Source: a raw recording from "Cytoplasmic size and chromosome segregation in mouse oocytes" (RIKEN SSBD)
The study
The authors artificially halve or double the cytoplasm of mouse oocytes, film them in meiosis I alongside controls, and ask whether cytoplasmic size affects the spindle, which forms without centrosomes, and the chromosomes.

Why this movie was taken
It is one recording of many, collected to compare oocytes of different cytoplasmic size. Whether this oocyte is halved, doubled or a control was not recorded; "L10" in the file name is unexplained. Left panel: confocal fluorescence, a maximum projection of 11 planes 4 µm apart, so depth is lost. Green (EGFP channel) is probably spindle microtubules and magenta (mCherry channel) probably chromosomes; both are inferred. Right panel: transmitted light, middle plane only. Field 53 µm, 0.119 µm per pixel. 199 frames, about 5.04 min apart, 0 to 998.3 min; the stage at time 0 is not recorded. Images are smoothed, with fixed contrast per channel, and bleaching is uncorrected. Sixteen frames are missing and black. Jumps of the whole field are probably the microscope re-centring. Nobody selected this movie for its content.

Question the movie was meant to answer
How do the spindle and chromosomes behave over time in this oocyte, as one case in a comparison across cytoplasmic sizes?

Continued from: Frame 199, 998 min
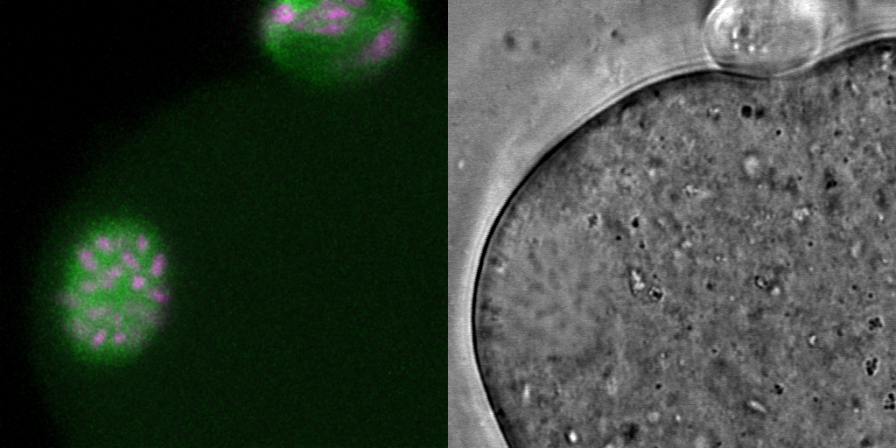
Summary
A mouse oocyte divides without centrosomes, so chromatin-driven microtubule assembly and acentriolar organizing centres must together make a bipolar spindle, and the spindle's position near the cortex allows the cell to shed only a small polar body. This oocyte began in prophase I with its nucleus intact, lost it between 61 and 71 min, and had presumed microtubules rising around condensed chromosomes from 86 min. Chromosomes moved to the surface of a microtubule mass by about 166 min, formed a ring at 297 min and an edge-on plate at 363 min. Anaphase I began between 464 and 474 min, and the sets separated from 18 to 28 µm by 489 min as the polar body formed. The microtubule bridge was undetectable by 550 min. With no nucleus re-forming, a bipolar meiosis II spindle had appeared by 565 min and held a plate at 595 min. It stayed beneath the cortex, turned between end-on and side-on views, and kept about 20 unsegregated bodies, presumably sister-chromatid pairs, to 998 min, consistent with metaphase II arrest.

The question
This movie answers partly. It shows one oocyte assembling a spindle, aligning chromosomes (297–464 min), separating two sets (474–489 min) and holding meiosis II chromosomes (565–998 min). Between six and a half and seven hours separate nuclear breakdown from anaphase. A few bodies trail one set at first, but none stays at the midzone, although the first minutes of anaphase fell in a missing frame. Chromosomes were spread over nearly 15 µm of a 24 µm spindle at 464 min, which tilt alone does not easily explain, so alignment may have been incomplete at anaphase. About 20 bodies at 781 and 998 min are compatible with a normal count, but overlap prevents proof of euploidy.

It cannot show an effect of size. Arcs fitted to the cytoplasm's edge before anaphase suggest a diameter of 66–79 µm, close to the 70–80 µm reported for mouse oocytes (PMC4728387); similar fits to three other oocytes of the set give about 68, 55 and 57 µm. An ordinary oocyte is the likeliest reading, but no size class was recorded.

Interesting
1. The meiosis II spindle became bipolar by 565 min, within about 15 min of the bridge vanishing, whereas bipolarity in meiosis I was clear only about four hours after nuclear breakdown. Other mouse oocytes took 3.4 hours in meiosis I and about 0.1 hour in meiosis II, with regulators more abundant in meiosis II as a proposed cause (PMC7253481). Inherited microtubules or organizing centres might also help. The contrast is fairly sure, though end-on views could hide earlier meiosis I poles; the cause here is speculative. Photoactivating midzone tubulin and labelling pericentrin would test inheritance.

2. Polar body chromosomes stayed in separate groups among microtubules for over 400 min without orderly segregation. The polar body may keep M-phase activity but lack organized poles. The persistence is clear, the explanation uncertain. A Cdk1 sensor with pole and kinetochore markers would test it.

3. The meiosis II spindle's projected distance from the polar body's larger chromosome group fluctuated between 23 and 32 µm from 595 to 716 min, then rose from about 30 µm to 38–40 µm by 857–882 min and levelled off, with its gap to the cortex nearly constant to 852 min. Cortical actin flow might slide it, but oocyte rolling or polar body movement could contribute. I am moderately sure of the change, not its cause. Three-dimensional tracking with cortical landmarks and Arp2/3 inhibition would distinguish these.

